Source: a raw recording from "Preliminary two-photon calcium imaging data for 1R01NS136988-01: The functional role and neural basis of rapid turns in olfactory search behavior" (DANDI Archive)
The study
In the fly central complex, GLNO neurons relay self-motion information through the paired noduli to the compass (EPG) neurons, which track heading. The authors image GLNO neurons in tethered flying Drosophila during mechanical or visual stimulation simulating rotation at different speeds, to ask how mechanosensation helps estimate self-rotation during rapid turns.

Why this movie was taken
It is one of many such sessions from several flies, here with visual yaw motion; it was not chosen for what it shows and may be uneventful. Female, 3 days old (sub-21), R76E11-Gal4 driving UAS-GCaMP7f and UAS-tdTomato. Left panel: GCaMP7f, brighter with calcium. Right panel: tdTomato, activity-independent reference, same field. The file's channel labels appear swapped, so this assignment is inferred. The two noduli lie one above the other; which is the fly's left is not stated. The clip is an excerpt of a longer recording, 0 to 59.67 s, 157 frames about 0.38 s apart, each averaging 6 raw frames, which blurs faster changes. Background subtracted, lightly smoothed, fixed contrast set separately per panel; motion and bleaching uncorrected. Scale, stimulus times and wing movements are not available.

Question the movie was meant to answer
Does calcium in the GLNO neurons of the two noduli change during visual yaw motion in flight, and if so where and when, relative to the reference channel?

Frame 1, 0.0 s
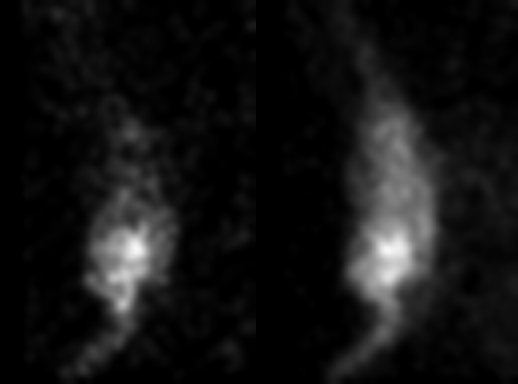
GLNO neurons collect input in the gall and lateral accessory lobe on each side of the brain and send axons to the noduli, a pair of small neuropils beside the midline. Connectome work shows that they synapse there onto PEN neurons, which can shift the EPG heading bump around the compass. A turn should therefore unbalance the two sides, with GLNO calcium rising in one nodulus relative to the other. Visual yaw tests whether optic flow alone produces that imbalance, separately from mechanosensory input.

At this moment, calcium-dependent signal is concentrated in the lower nodulus, where GCaMP7f marks a bright core, a fainter surround and the axon bundle entering from below. The upper nodulus is barely visible with GCaMP7f, although tdTomato shows GLNO terminals filling it and a thin tract tapering away from its far end. tdTomato is also brightest in the lower core, so denser membrane or better focus explains part of the difference. The GCaMP7f contrast between noduli looks steeper than the tdTomato contrast, which hints at higher calcium in the lower terminals, but unequal sensor expression or the separate display scaling could do the same. One frame cannot separate a response from baseline; changes in GCaMP7f without matching tdTomato changes will be the test.

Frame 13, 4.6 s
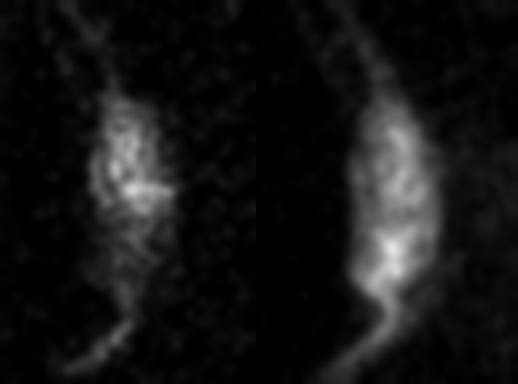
The GLNO population has switched sides: terminals in the upper nodulus now carry most of the calcium, while those in the lower one have fallen to a dim mesh. The reversal occurs between 3.8 and 4.6 s. Before that, GCaMP7f stayed dominant in the lower nodulus and only fluctuated there. tdTomato still marks the lower core as brightest and changes only modestly in the upper nodulus, so a focus shift or fixed expression difference cannot readily explain the exchange. This also strengthens the reading that the lower terminals held more calcium at the start.

The opposite-signed changes fit left and right GLNO neurons tuned to opposite turns, probably switched by a change in visual motion or the fly's own turning; stimulus times are missing, so the cause is unresolved. Such a flip would reverse the imbalance delivered to PEN neurons. The upper tract also brightens with GCaMP7f, as expected if it supplies the upper nodulus. The lower axon bundle stays visible, so calcium fell mainly in the lower terminals.

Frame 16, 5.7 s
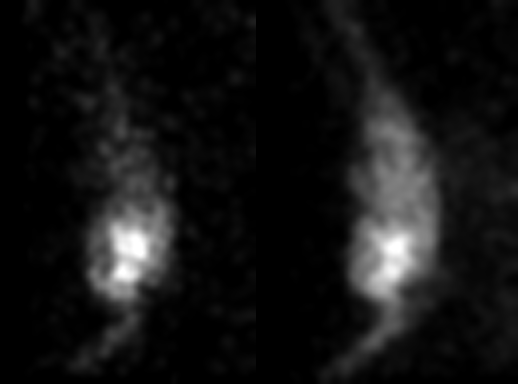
The GLNO population has swung back: lower terminals again hold most of the calcium, with a core brighter than the upper nodulus reached during its turn, so the earlier switch lasted only about a second. The handover has a middle phase. Upper terminals still lead at 5.0 s, patchily, then by 5.4 s they have weakened to a modest lead over a partly refilled lower nodulus. The lower core then surges within a single frame step as the upper nodulus falls to a faint mesh.

The upper neurons probably reduced their firing first, with GCaMP7f decay stretching the fade, before the lower ones were driven hard. This could reflect a pause between opposite rotations, visual or self-generated. tdTomato shifts the same way on each side, but by only about a tenth, which fits GCaMP7f bleed-through and cannot explain the exchange.

The lower axon bundle fades with GCaMP7f until 5.4 s, after its terminals had already dimmed, then roughly doubles relative to tdTomato as the terminals surge. Calcium therefore changes along the axons as well as near release sites, with the fall in the axons coming later.

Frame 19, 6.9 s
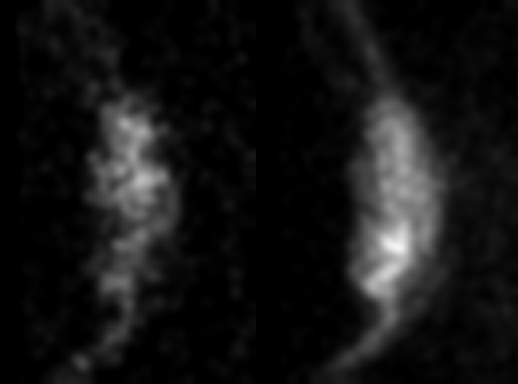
The GLNO population reverses again, and upper terminals lead by 6.9 s. Lower terminals hold high calcium through 6.1 s, with the signal extending into a lobe beside the core. Over the next two steps, lower GCaMP7f falls to a dim remnant while the upper nodulus fills in patchily. Both changes are already under way at 6.5 s, when the lower core still leads.

This overlap suggests that drive shifts between sides almost together, with slow GCaMP7f decay prolonging the lower signal; it weakens my earlier suggestion of a pause between rotations. Reciprocal inhibition upstream or opposite tuning of each side's inputs could produce it. A second upper-dominant episode about two seconds after the first hints at alternating yaw or repeated turns, but two episodes cannot establish a rhythm.

tdTomato rises by about a tenth in the upper nodulus and falls slightly in the lower one. Such opposite changes, matched to each side's GCaMP7f, look more like bleed-through than motion, and the lower core stays bright while its GCaMP7f counterpart collapses.

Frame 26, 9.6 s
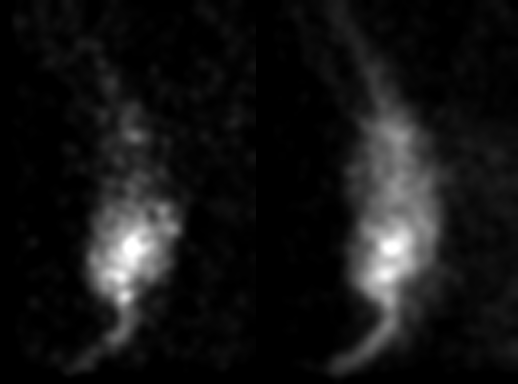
The GLNO population completes its second upper-dominant episode and returns to the lower side. Upper terminals peak near 7.6 s, with bright patches, while GCaMP7f in the lower nodulus almost disappears. By 8.4 s the upper signal has dropped and the lower has partly recovered. Both noduli stay dim and nearly balanced through 8.8 s, before the lower core surges over the next two steps and the upper nodulus fades.

Because the lower terminals regain some calcium during the balanced phase, slow GCaMP7f decay in the upper ones cannot alone explain it. The earlier return to lower dominance also passed near balance, so a brief spell of weak rotation, visual or self-generated, is plausible again for this direction of switching.

The lower axon bundle nearly vanishes with GCaMP7f around 7.3–7.6 s, after its terminals had already dimmed, and is clear at 9.6 s, far exceeding its tdTomato change. Axonal calcium therefore changes again in the same direction as terminal calcium. tdTomato dips a few per cent near 8.8 s beyond what GCaMP7f bleed-through would give, so there is slight motion, too little to explain the exchange.

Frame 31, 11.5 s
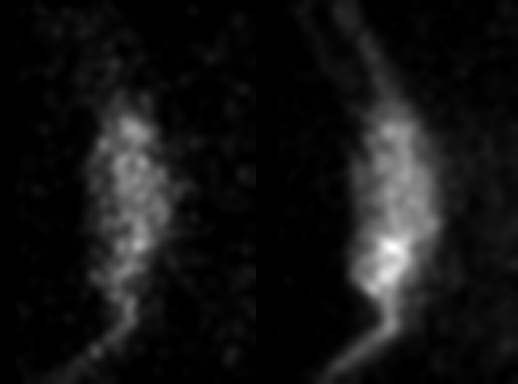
The GLNO population stays lower-dominant for about a second and a half, then begins a third shift toward the upper side. From 9.6 to 11.1 s, GCaMP7f in the lower terminals fluctuates, dipping around 9.9–10.3 s and recovering by 10.7 s, while the upper nodulus stays faint. This suggests sustained but uneven drive, perhaps from a longer rotation in one direction. By 11.5 s the lower core has collapsed to a patchy mesh and upper terminals have filled in, taking a modest lead.

Such a steep fall in one step implies that lower GLNO neurons lost most of their drive abruptly, since GCaMP7f cannot report calcium loss instantly. Frame averaging could blend states before and after the switch, so the apparent near balance need not be a real pause. The lower axon bundle dims but persists. tdTomato keeps its bright lower core, ruling out motion as the main cause. The longer gap since the previous upward switch argues against a fixed two-second rhythm.

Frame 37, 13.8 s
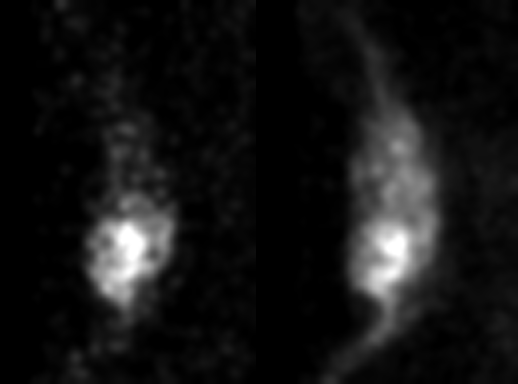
The GLNO population completes a brief third upper-dominant episode, then returns strongly to the lower side. Upper terminals strengthen at 11.9 s, then fade over about a second. GCaMP7f in the lower nodulus bottoms out by 12.2–12.6 s and recovers only weakly by 13.0 s, when both sides are dim and the lower has a slight lead. The lower core then surges by 13.4 s and brightens further at 13.8 s.

All three returns to the lower side have now passed through a dimmer, near-balanced phase, so upper drive probably wanes before strong lower drive arrives. A slowing rotation before reversal would produce this, though GCaMP7f decay stretches the upper fade.

At 13.8 s the lower axon bundle is still faint with GCaMP7f despite peak terminal calcium. tdTomato there has dropped by about a quarter since 13.0 s, so a focus shift contributes; measured against tdTomato, axonal calcium has risen since then. A slow axonal rise behind the terminals would fit both. tdTomato's lower core stays bright throughout, so motion cannot explain the switch itself.

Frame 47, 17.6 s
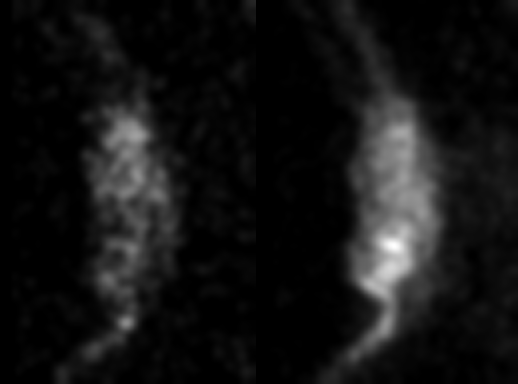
The GLNO population stays lower-dominant for about three seconds, apart from one deep lapse, then begins a fourth shift toward the upper side. Lower terminals hold high calcium through 14.9 s, weaken by 15.7 s and lose most of their GCaMP7f signal by 16.4 s, while the upper nodulus stays dim. They rebound by 16.8 s. By 17.6 s they have dropped to a patchy mesh and upper terminals take a modest lead.

The lapse shows that lower calcium can collapse without a matching upper rise, and that near balance need not end in a switch. Lower drive probably paused, as it would if rotation briefly slowed, then resumed in the same direction. Reciprocal inhibition alone therefore explains the pattern less well. tdTomato keeps its bright lower core through the lapse, arguing against motion.

With GCaMP7f, the lower axon bundle strengthens from 14.2 to 15.3 s although its terminals are level and then declining, and it persists as they dim. It gains far more than tdTomato does there, so axonal calcium probably builds and clears more slowly than terminal calcium, with focus contributing less.

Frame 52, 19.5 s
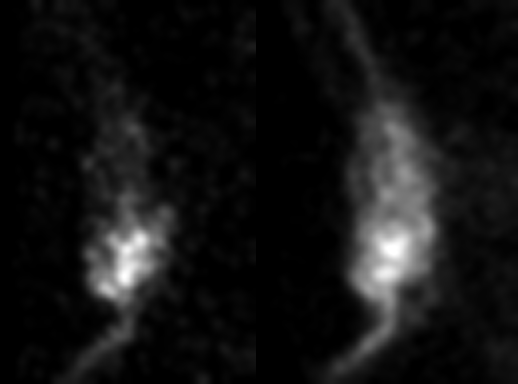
The GLNO population ends its fourth upper-dominant episode, the weakest so far, and returns to the lower side in two stages. Upper terminals keep a modest lead through 18.0 s, when the lower ones are at their dimmest. By 18.4 s GCaMP7f has jumped in the lower core while the upper nodulus still holds much of its signal. The lower signal then spreads but loses intensity through 19.1 s as the upper fades, before a strong surge at 19.5 s.

Lower drive therefore arrived before upper calcium had cleared, so a dim, balanced phase is not a fixed part of this switch. Probably the opposing drive came on abruptly, faltered, then strengthened, as with a quick reversal followed by uneven rotation, visual or self-generated.

The lower axon bundle is faint with GCaMP7f at 18.0 s and clearer at 19.5 s, although tdTomato there falls, so axonal calcium did rise after the terminals refilled. tdTomato's lower core broadens and brightens slightly, as bleed-through would produce, but far too little to explain the GCaMP7f surge.

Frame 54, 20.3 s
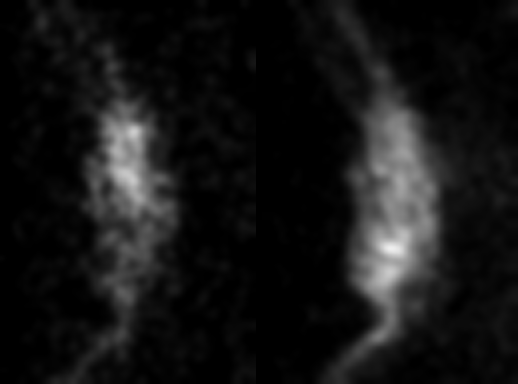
The GLNO population reverses a fifth time, cutting short the lower surge at its height. By 19.9 s GCaMP7f in the lower terminals has lost much of its brightness while the upper nodulus has filled in, so the two sides are nearly equal. By 20.3 s the lower nodulus is a dim mesh and the upper terminals hold a clear lead along a central column.

Upper drive therefore began before lower calcium cleared. The lower fall and the upper rise keep pace with each other, each about two-thirds complete in the first step and finished in the second. The two sides probably exchanged drive together rather than one winding down first, as in a fast reversal of visual motion or a rapid turn attempt by the fly. The lower side had led for only about a second and a half, so episode lengths remain irregular.

The lower axon bundle dims and the upper tract gains faint GCaMP7f, consistent with activity changing along the axons. tdTomato's lower core shrinks and dims by the small amount that lost bleed-through would produce, so motion is not the main cause.

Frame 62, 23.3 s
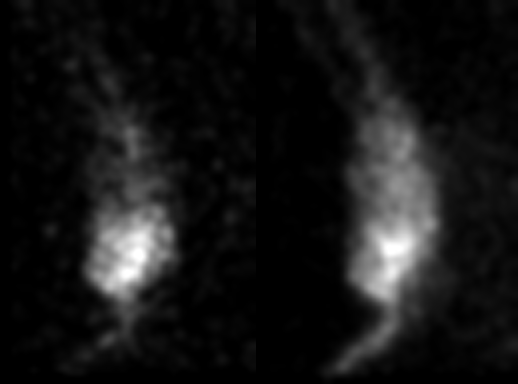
The GLNO population completes its longest upper-dominant episode so far, close to three seconds, then returns abruptly to the lower side. Upper terminals hold their lead from 20.3 s as GCaMP7f in the lower nodulus falls almost to background by 21.4 s. The upper signal sags at 21.8–22.2 s, recovers at 22.6 s, and still leads modestly at 22.9 s, when the lower terminals have partly refilled. One step later the lower core surges while the upper nodulus drops to a faint mesh.

Unlike several earlier returns, this one has no clearly dim phase: lower calcium starts to rise while the upper side keeps about three-quarters of its peak. Upper drive therefore probably ended abruptly rather than waning first. That fits a quick reversal of rotation, visual or self-generated, although frame averaging could blend the two states.

The lower axon bundle reaches its faintest GCaMP7f late in the upper episode, after its terminals emptied, and is only beginning to recover during the surge, so axonal calcium again trails the terminals. tdTomato's lower core broadens at 23.3 s, but bleed-through or motion cannot explain so large a surge.

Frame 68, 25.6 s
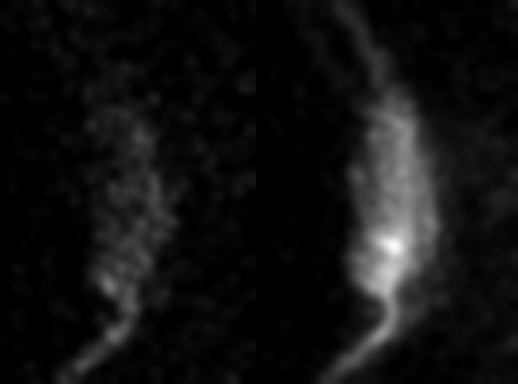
The GLNO population holds lower-side dominance for about a second and a half, then lets it collapse without the upper side taking over. Lower terminals keep a bright GCaMP7f core through 24.9 s while upper calcium fades. The lower signal then drops sharply by 25.2 s and falls to a dim mesh by 25.6 s. Upper terminals regain at most a trace, leaving the noduli nearly balanced.

As in the lapse near 16.4 s, lower neurons probably lost their drive without strong recruitment of the opposite side. A pause or slowing of rotation, visual or self-generated, would do this and briefly remove most of the imbalance sent to PEN neurons. The next frames must show whether this is a lapse or the start of a switch.

tdTomato keeps its bright lower core, so motion cannot explain the collapse. The lower axon bundle strengthens with GCaMP7f during lower dominance and now outshines its terminals; tdTomato sharpens there too, so focus probably contributes, though lingering axonal calcium is possible.

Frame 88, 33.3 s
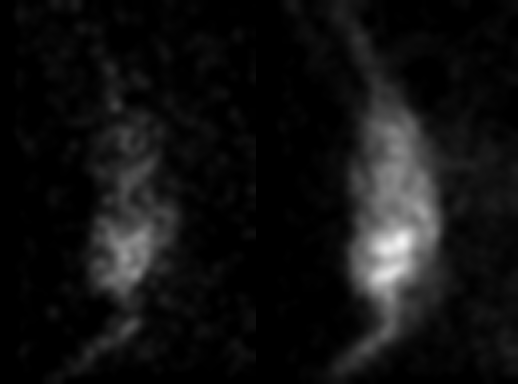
The GLNO population follows the collapse with a complete, brief switch to the upper side, then alternates again. Upper terminals take a clear lead at 26.4 s while the lower nodulus stays dim. Both sides share the signal at 26.8 s, and by 27.2 s the lower core has surged. The collapse was therefore the first stage of a switch, separated from upper recruitment by under a second.

Lower terminals then stay active from 27.2 to 30.6 s, sagging only mildly, consistent with sustained rotation in one direction, visual or self-generated. By 31.0 s lower calcium has nearly halved and the upper nodulus has filled. Upper terminals lead strongly at 31.4 s, then fade through 32.5 s, leaving both sides dim before a weak lower lead appears at 32.9–33.3 s.

That last lower signal is well below its 27–31 s level although tdTomato's lower core is about as bright, so drive is weaker or a response is still building.

The lower axon bundle is bright with GCaMP7f at 28.3 and 30.6 s and nearly absent at 32.1 s, while tdTomato there changes much less. This favours real axonal calcium changes following lower-side activity.

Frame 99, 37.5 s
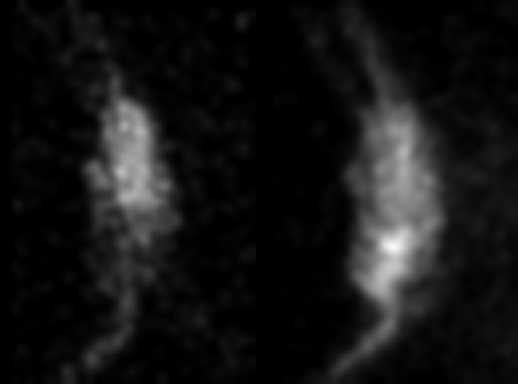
The GLNO population runs through two quick alternations and begins a third. The weak lower lead at 33.3 s grows into a strong one at 33.7 s, so that response was still building, but it is cut short: both sides are near balance at 34.0 s and upper terminals lead clearly at 34.4–34.8 s. Upper calcium then fades into dim balance at 35.2 s before the lower core surges through 36.3 s. Lower GCaMP7f has fallen well back by 36.7 s, upper terminals lead by 37.1 s, and at 37.5 s they form a bright column while the lower nodulus is nearly empty.

Lower drive probably waned before strong upper drive arrived at 37.1 s, so a faltering phase can precede switches in either direction, as with rotation slowing before reversal, visual or self-generated.

The lower axon bundle stays visible with GCaMP7f at 37.5 s despite its emptied terminals, dimmer than at 36.7 s, so axonal calcium probably clears more slowly. tdTomato's lower core narrows and a central column sharpens in the upper nodulus, matching each side's GCaMP7f as bleed-through would, and cannot explain the reversal.

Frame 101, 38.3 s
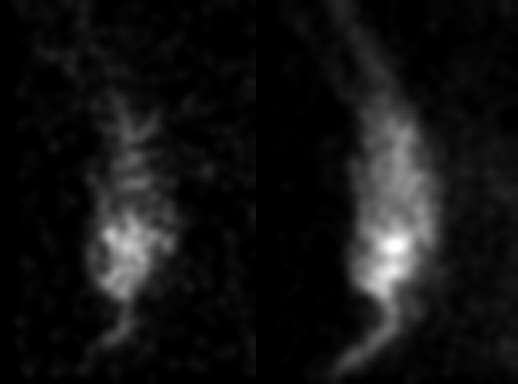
The GLNO population cuts its strong upper-side episode short and returns to lower dominance within about 0.8 s. By 37.9 s the bright GCaMP7f column in the upper nodulus has broken into dim patches, while the previously almost empty lower terminals have begun to fill. One step later the lower nodulus carries a broad, bright signal and the upper retains only a faint mesh.

Because lower calcium rises as upper calcium falls, the near-even stage at 37.9 s is better read as an overlapping exchange, or two states blended by frame averaging, than as a pause. GCaMP7f's half-decay in other fly neurons is about 0.28 s [PMC10060165], so upper neurons probably lost most of their drive abruptly, as in a quick reversal of rotation, visual or self-generated.

As the terminals brighten, the near part of the lower axon bundle recovers GCaMP7f while its far part is still dimming. Axonal calcium thus seems to follow its terminals with a delay that is longer farther from the nodulus. tdTomato's lower core brightens and gains a second bright patch, as bleed-through or slight motion would produce, but the upper nodulus loses far more GCaMP7f than tdTomato.

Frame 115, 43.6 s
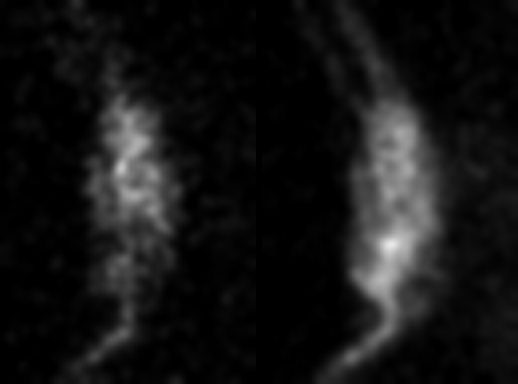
The GLNO population keeps mostly to the lower side from 38.3 to 42.8 s, then hands over to the upper side at 43.2–43.6 s. Lower calcium is uneven: GCaMP7f peaks in the core at 39.0 s, sags to 40.2 s, rebounds at 40.5 s, lapses again to near balance at 41.3 s, recovers by 41.7 s and fades by 42.8 s. The first sag brings no upper recruitment, so lower drive probably weakened and resumed, as with rotation of varying speed, visual or self-generated.

In the second lapse upper terminals do gain modestly, and at 41.7 s they keep that signal alongside strong lower activity while tdTomato barely changes. The two sides are therefore not strictly reciprocal, unless averaging blended two states or upper GCaMP7f was still decaying. The dim stage at 42.8 s suggests that lower drive waned before upper drive became strong.

At 43.6 s tdTomato's lower core shrinks and the upper tract resolves into two strands, so the tissue or focus shifted. That may exaggerate the lower loss, but tdTomato's core still leads, so it cannot explain the reversal. The lower axon bundle again outlasts its terminals with GCaMP7f.

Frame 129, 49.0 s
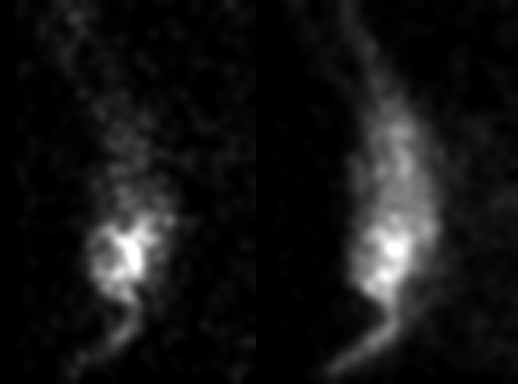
The GLNO population sustains its longest upper-side episode, then returns forcefully to the lower side. Upper terminals lead without interruption from about 43.2 to 47.4 s, with patchy GCaMP7f, consistent with prolonged rotation in one direction, visual or self-generated. By 47.8 s upper calcium has waned, and both noduli stay dim and nearly balanced for about a second. The lower core then surges by 49.0 s as the upper nodulus falls to a faint mesh, again suggesting that upper drive falters before strong lower drive arrives.

The lower surge looks brighter than the long upper episode, but tdTomato is also brighter in the lower nodulus by a similar factor. Relative to tdTomato the two sides reach comparable peaks, so more labelled membrane or better focus explains most of the difference and weaker upper drive is not needed.

tdTomato's lower core is already bright at 48.2 s while GCaMP7f there is low. Its slight further brightening at 49.0 s fits bleed-through, and most of the surge is calcium.

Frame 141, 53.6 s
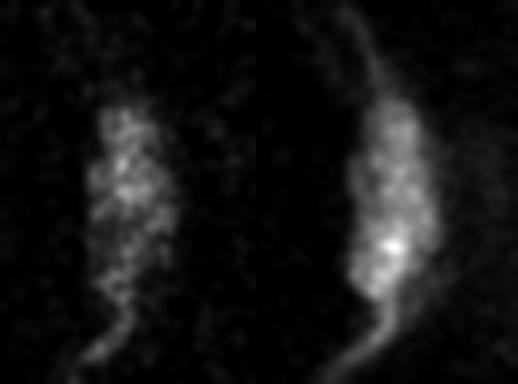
The GLNO population keeps the lower side dominant from 49.0 to 52.8 s, then switches to the upper side by 53.6 s. GCaMP7f in the lower terminals lapses sharply at 50.9 s, to about half, recovers one step later and sags more mildly near 52.0 s, while the upper nodulus stays faint. Weakened lower drive therefore again fails to recruit the other side, which fits rotation of uneven speed in one direction, visual or self-generated.

The lower terminals are strong again at 52.8 s, so this switch has no long decline beforehand, unlike the one near 43 s. Lower GCaMP7f drops at 53.2 s, a step before the upper nodulus fills. Lower drive probably ended abruptly, and the dim mesh still there at 53.6 s may be GCaMP7f decaying as upper terminals begin to respond.

tdTomato's lower core narrows and the upper nodulus brightens slightly at 53.6 s, the opposite changes expected from bleed-through, but that core still leads and cannot explain the reversal. The lower axon bundle again outlasts its terminals with GCaMP7f.

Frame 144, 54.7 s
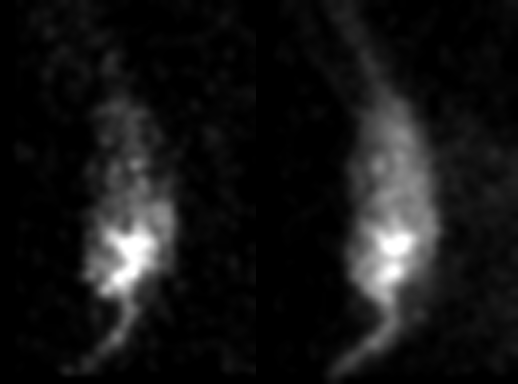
The GLNO population ends a brief upper-side episode of about a second and returns abruptly to lower dominance. Lower terminals dim further at 53.9 s while the upper ones hold their lead, supporting the earlier guess that the lower mesh at 53.6 s was GCaMP7f still decaying. By 54.3 s the lower nodulus has partly refilled while upper calcium remains largely intact. One step later the lower core surges and the upper nodulus falls to a faint mesh.

Lower drive therefore began before the upper side had waned, and upper neurons then probably lost their input abruptly. This resembles the overlapping exchange near 38 s and suggests a quick reversal of rotation, visual or self-generated, although averaging could blend two states at 54.3 s.

The lower axon bundle fades with GCaMP7f at 53.9 s and recovers by 54.7 s, roughly following its terminals this time. tdTomato's lower core enlarges into two bright patches and the upper nodulus dims slightly, so motion or bleed-through contributes, but far too little to explain the exchange.

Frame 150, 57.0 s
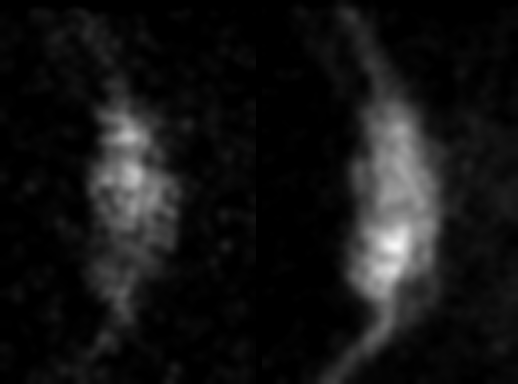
The GLNO population lets lower-side activity collapse, partly restores it, then switches abruptly to the upper side. Lower terminals stay strongly active through 55.5 s, lose most of their GCaMP7f signal by 55.8 s and reach a dim, nearly balanced state at 56.2 s, with little upper recruitment. A weak lower rebound follows at 56.6 s. One step later the upper terminals fill in with a clear lead, while the lower nodulus drops to a faint mesh.

Lower drive probably failed first and briefly resumed before opposing drive arrived, as with rotation that slows unevenly and then reverses, visual or self-generated. Near balance therefore does not reveal which side will be active next.

tdTomato's lower core dims slightly at 56.2 s and recovers at 56.6 s, so motion may exaggerate the rebound; its persistence at 57.0 s rules out motion as the main cause of the switch. At 57.0 s the upper tract gains GCaMP7f and the lower axon bundle fades, while tdTomato in both changes little, supporting axonal calcium changes on each side this time.

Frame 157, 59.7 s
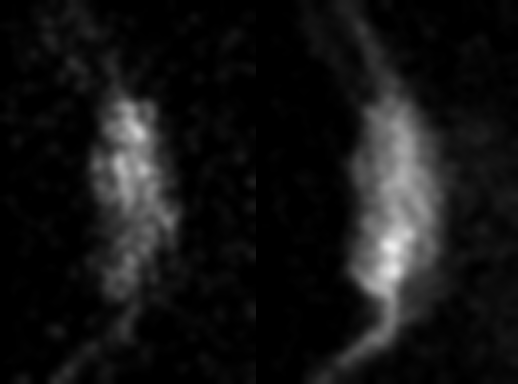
The GLNO population sustains upper-side activity, lets it fade, and makes only a weak return to the lower side before upper terminals recover. Upper GCaMP7f is strongest around 57.4–57.8 s, wanes by 58.9 s, and gives a modest lower lead at 59.3 s. One step later the upper side leads again, while the lower terminals dim only slightly.

The weak lower lead near 33.3 s grew into a strong response within a step, but this one stalls at about half the usual lower peak: waning upper drive need not bring a lower surge. Upper neurons probably lost drive briefly and regained it, as in rotation that slows or barely reverses and then resumes, visual or self-generated.

tdTomato's lower core narrows and dims at 59.7 s while its upper signal rises slightly, as bleed-through would produce, and the upper tract shows two strands, so focus may shape the last frame. The upper nodulus changes far less with tdTomato than with GCaMP7f.

Across the clip, calcium in the two noduli repeatedly shifts in largely opposite directions, beyond what tdTomato explains. Without stimulus times or wing movements, linking this to visual yaw remains inference.

